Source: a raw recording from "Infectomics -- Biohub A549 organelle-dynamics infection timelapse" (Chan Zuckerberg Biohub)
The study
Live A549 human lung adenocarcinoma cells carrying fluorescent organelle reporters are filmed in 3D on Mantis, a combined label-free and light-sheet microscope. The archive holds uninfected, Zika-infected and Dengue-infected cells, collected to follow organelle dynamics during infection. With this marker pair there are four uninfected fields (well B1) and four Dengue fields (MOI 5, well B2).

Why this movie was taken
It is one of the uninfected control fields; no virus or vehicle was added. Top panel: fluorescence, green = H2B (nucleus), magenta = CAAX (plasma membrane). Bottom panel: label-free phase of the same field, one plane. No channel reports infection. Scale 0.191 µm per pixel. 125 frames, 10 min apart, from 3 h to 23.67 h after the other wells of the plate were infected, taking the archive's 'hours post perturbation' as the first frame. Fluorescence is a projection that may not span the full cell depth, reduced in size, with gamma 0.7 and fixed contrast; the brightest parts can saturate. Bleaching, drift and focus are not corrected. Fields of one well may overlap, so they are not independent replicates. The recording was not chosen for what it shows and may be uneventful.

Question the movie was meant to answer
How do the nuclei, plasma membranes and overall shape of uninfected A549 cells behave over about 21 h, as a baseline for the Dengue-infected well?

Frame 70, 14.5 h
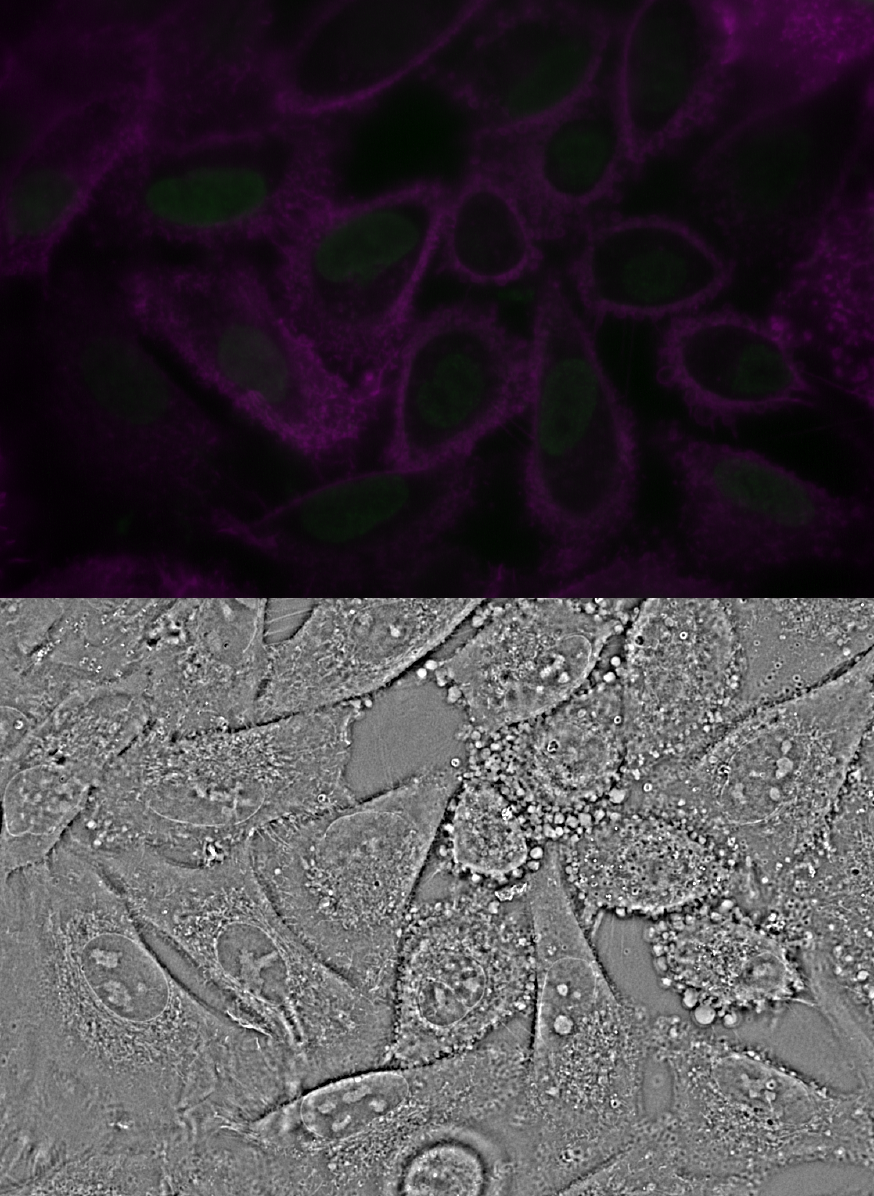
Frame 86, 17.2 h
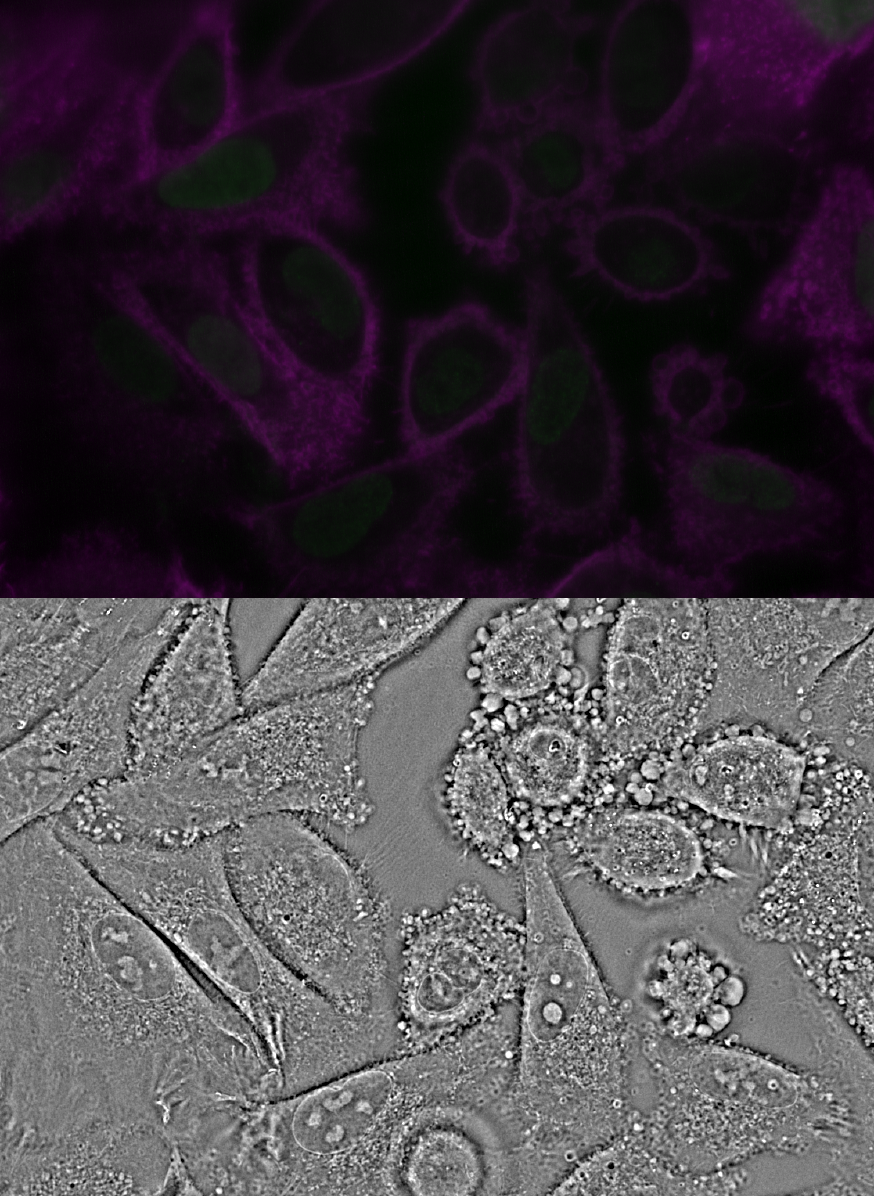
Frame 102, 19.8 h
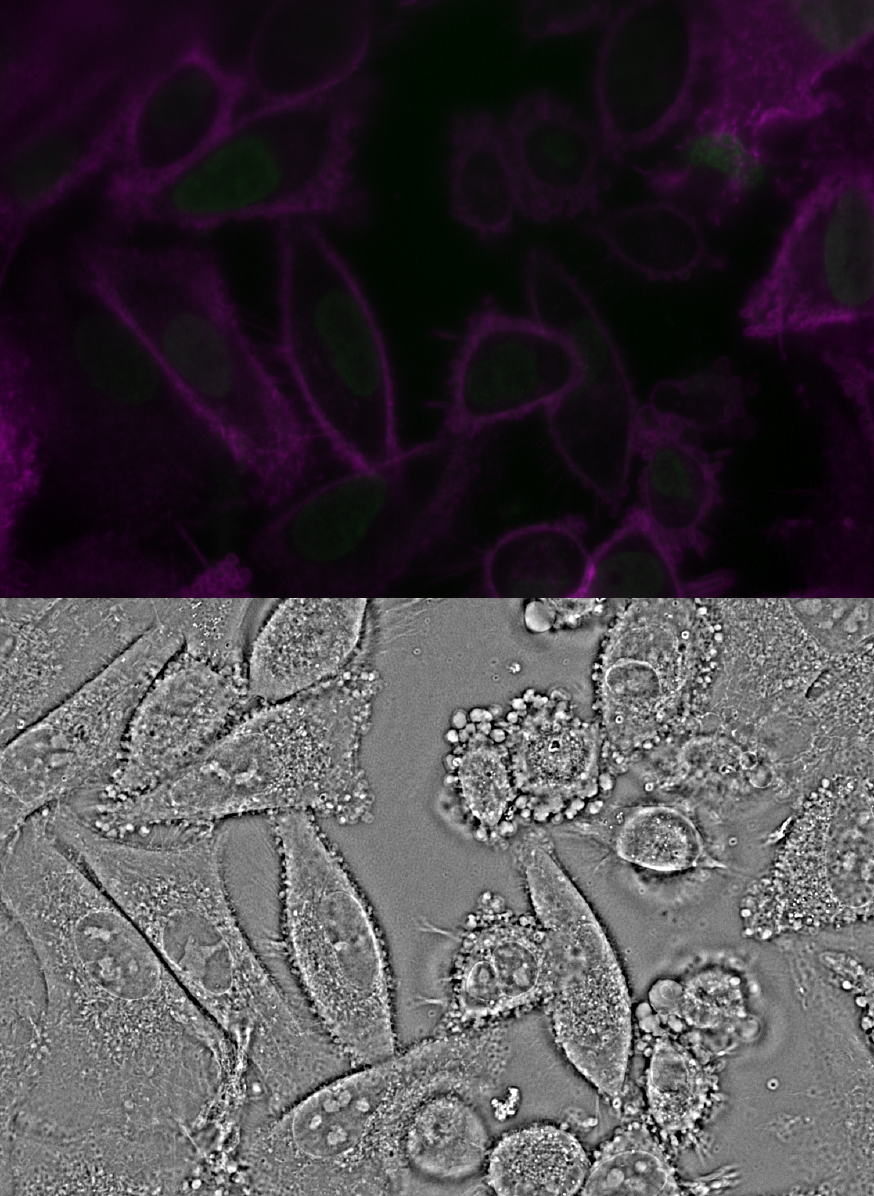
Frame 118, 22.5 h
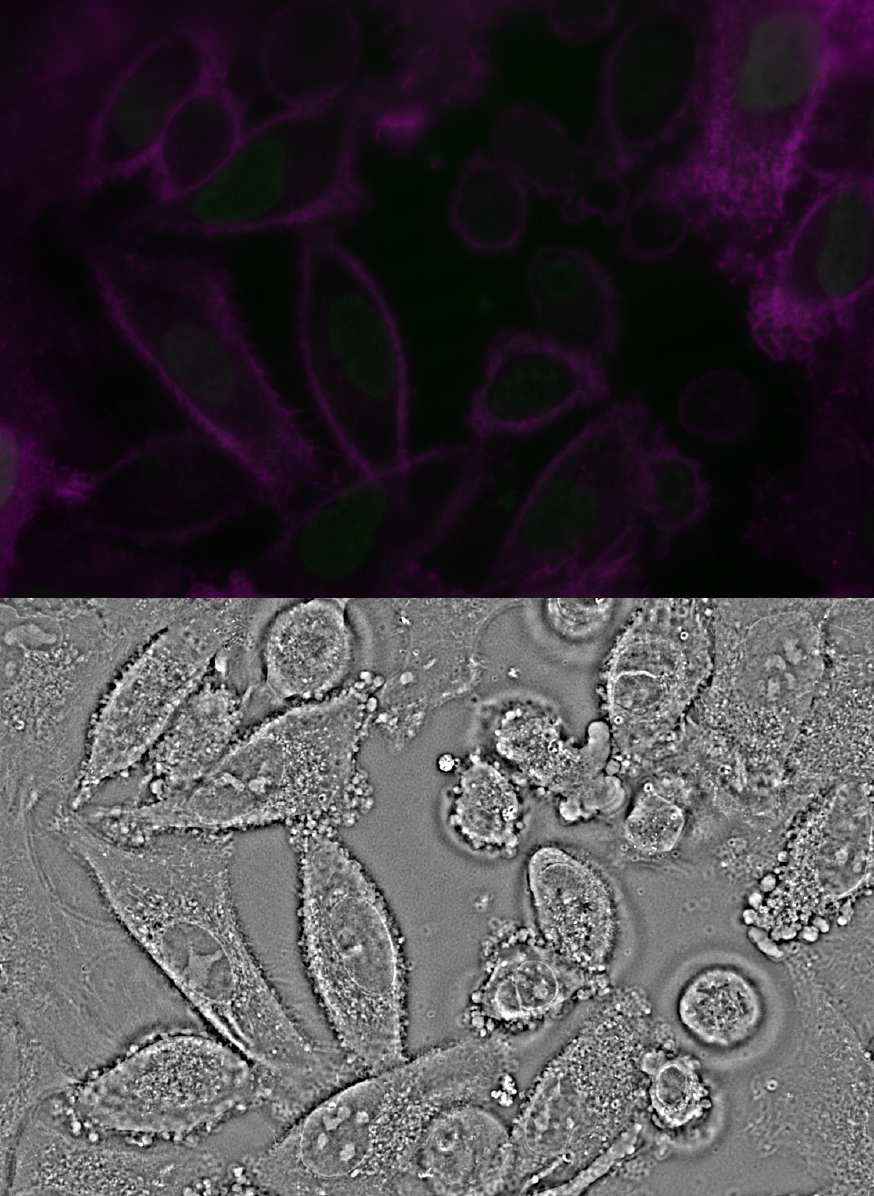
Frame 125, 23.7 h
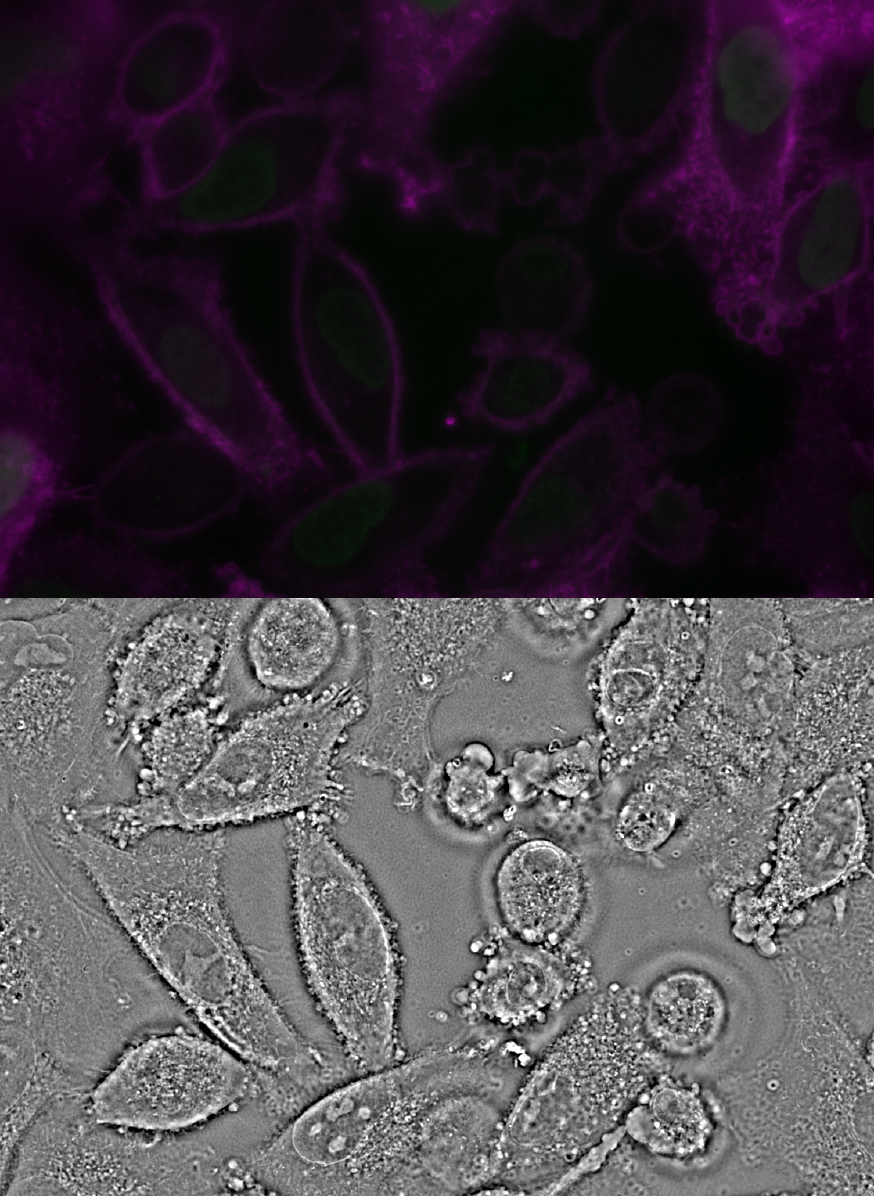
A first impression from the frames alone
Late-arriving, strongly labelled cells look flatter than long-imaged central cells: a possible light-dose comparison inside the field. Seen: after about 12 h the strongest CAAX lies in cells at the field edges. Late in the movie the upper right cell has a comparatively bright H2B nucleus, stays flat and spreads, and the CAAX-rich round cell entering at the bottom reflattens. The long-resident central cells are dim, contracted and blebbing. Inference: less-bleached cells have probably received less light, so residual reporter brightness could serve as a rough dosimeter and test whether light drives the contraction. Against it: the bright right-edge cell later beads and contracts, the dim nucleolus-rich cell near the bottom stays flat, and flat cells put more membrane in the imaged layer, which raises CAAX whatever the dose.

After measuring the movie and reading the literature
Picture middles fade and empty more than edges
In all six recordings checked the middle of the picture faded more and lost more cell cover than its margin, but newly arrived cells were not reliably flatter, so damage by the imaging light is possible and not shown.

The decisive test, contraction against known light exposure with unlit cells, cannot be made from these files. The nearest substitute came out without support: nuclei that entered from an edge were not significantly flatter in any of four control fields (17 entrants). That test is weak, since dim contracted nuclei are often lost and some tracks break or mislink.

A549 cells here begin as a flat sheet and, from about frame 40, contract, bead and bleb as their reporters fade. The first reader saw bright, flat cells at the margins late on. Two examples hold: an upper-right cell arriving at about frame 55 and a left-edge nucleus from frame 109 are the two flattest and brightest of 17 late nuclei. The upper-right cell narrows after frame 107. A bottom cell does round and respread, but its probable track is neither bright nor smooth.

Brightness does not predict flatness generally. H2B does so in one of four control fields. CAAX-bright tiles are rougher than dim ones in four of six fields and smoother in two.

What repeats is spatial. In six of six fields, four uninfected and two from the Dengue well, CAAX starts higher inside than at the rim and ends lower, and cell-free area grows more inside (p=0.031, a check, non-independent fields). Roughness agrees in only four of six fields.

Light concentrated on the field, with cells arriving from outside, would give the spatial pattern. That is inference. Field choice favouring covered centres explains part of it, although one field that started the other way still follows. Stress of the whole well over time also fits the absence of an entrant difference. The right-edge cell cited against light contracts only after tens of frames in view, which fits dose and clock time equally.

The data form matters. The projection may miss the tops of tall cells, phase is one plane, late interior values lie close to the black point and the brightest early pixels saturate. These could create the bright-is-flat impression; they less easily give the same spatial direction in every field.

The record reports none of this. The nearest paper opened, PMC12738901, already treats bleaching as an imperfect stand-in for phototoxicity, using controlled doses. What is left as new is a centre-rim pattern in this archive, useful mainly as a caution for comparing its infected and uninfected wells.

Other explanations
1. Clock-time stress of the whole well (medium, temperature, density) plus immigration (about 35% as main cause of contraction). For: roughness rises at rim and centre over the same period from about frame 40 in several fields; predicts no entrant difference. Against: does not by itself predict gaps centred on the field.
2. Field choice and regression to the mean (about 30% as main cause of the gap pattern). For: 5 of 6 interiors began with fewer gaps than their rims. Against: B1_000001 began with more gap inside (0.27 against 0.14), yet its interior gained and its rim lost gap.
3. Projection and focus. The fluorescence projection may omit part of tall cells, so contracted cells can look dim and flat ones bright; phase is one plane, so focus alters texture and a thin flat sheet may count as gap. This could produce the bright-is-flat impression; it could contribute to both spatial results but less easily gives the same direction in 6 of 6.
4. Expression differences. The brightest early cells often lay inside, so brightness is not dose alone.
5. Ordinary rounding or mitosis of the bottom cell: not excluded.
6. Phase edge artefact: a steady one cancels in late minus early; the CAAX result does not use phase.

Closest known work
Nearest, opened: PMC12738901 (PhotoFiTT, passages). Same: label-free scoring of light damage in adherent cells; it says photobleaching has been used as a proxy for phototoxicity and has become less reliable with very photostable proteins. Differs: controlled doses to separate fields with unexposed controls, no centre-rim or late-arrival comparison in one field.
PMC8718804 (passages opened; abstract). Same: phototoxicity in a human cancer line filmed for at least 24 h. Differs: motility readout; reports intensity mattering more than dose, which cautions against a simple dosimeter.
PMC10620154, PMC11567556: openings only, light damage in mitosis and organoids.
Left as new: only the centre-rim pattern of fading and cell-cover loss in this archive; the idea is known.

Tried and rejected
Raw phase SD as gap measure: missed a gap visible in frame 1; replaced by a band-passed measure that separated CAAX-dark from cell-covered areas there, with small false patches. First nuclear segmentation gave no output, rewritten. Tracks restart and may mislink, and dim contracted nuclei drop out, which biases against finding a difference; at least one of the five main entrants (from frame 36) may be a mislink. Pooled early-tracked against later-tracked nuclei: texture 22.3 against 20.8, p=0.36. Overlap test inconclusive. Pooled and Dengue parts of the last per-nucleus test stopped on an error, with no calls left. Phase-only cell scoring begun, not completed.

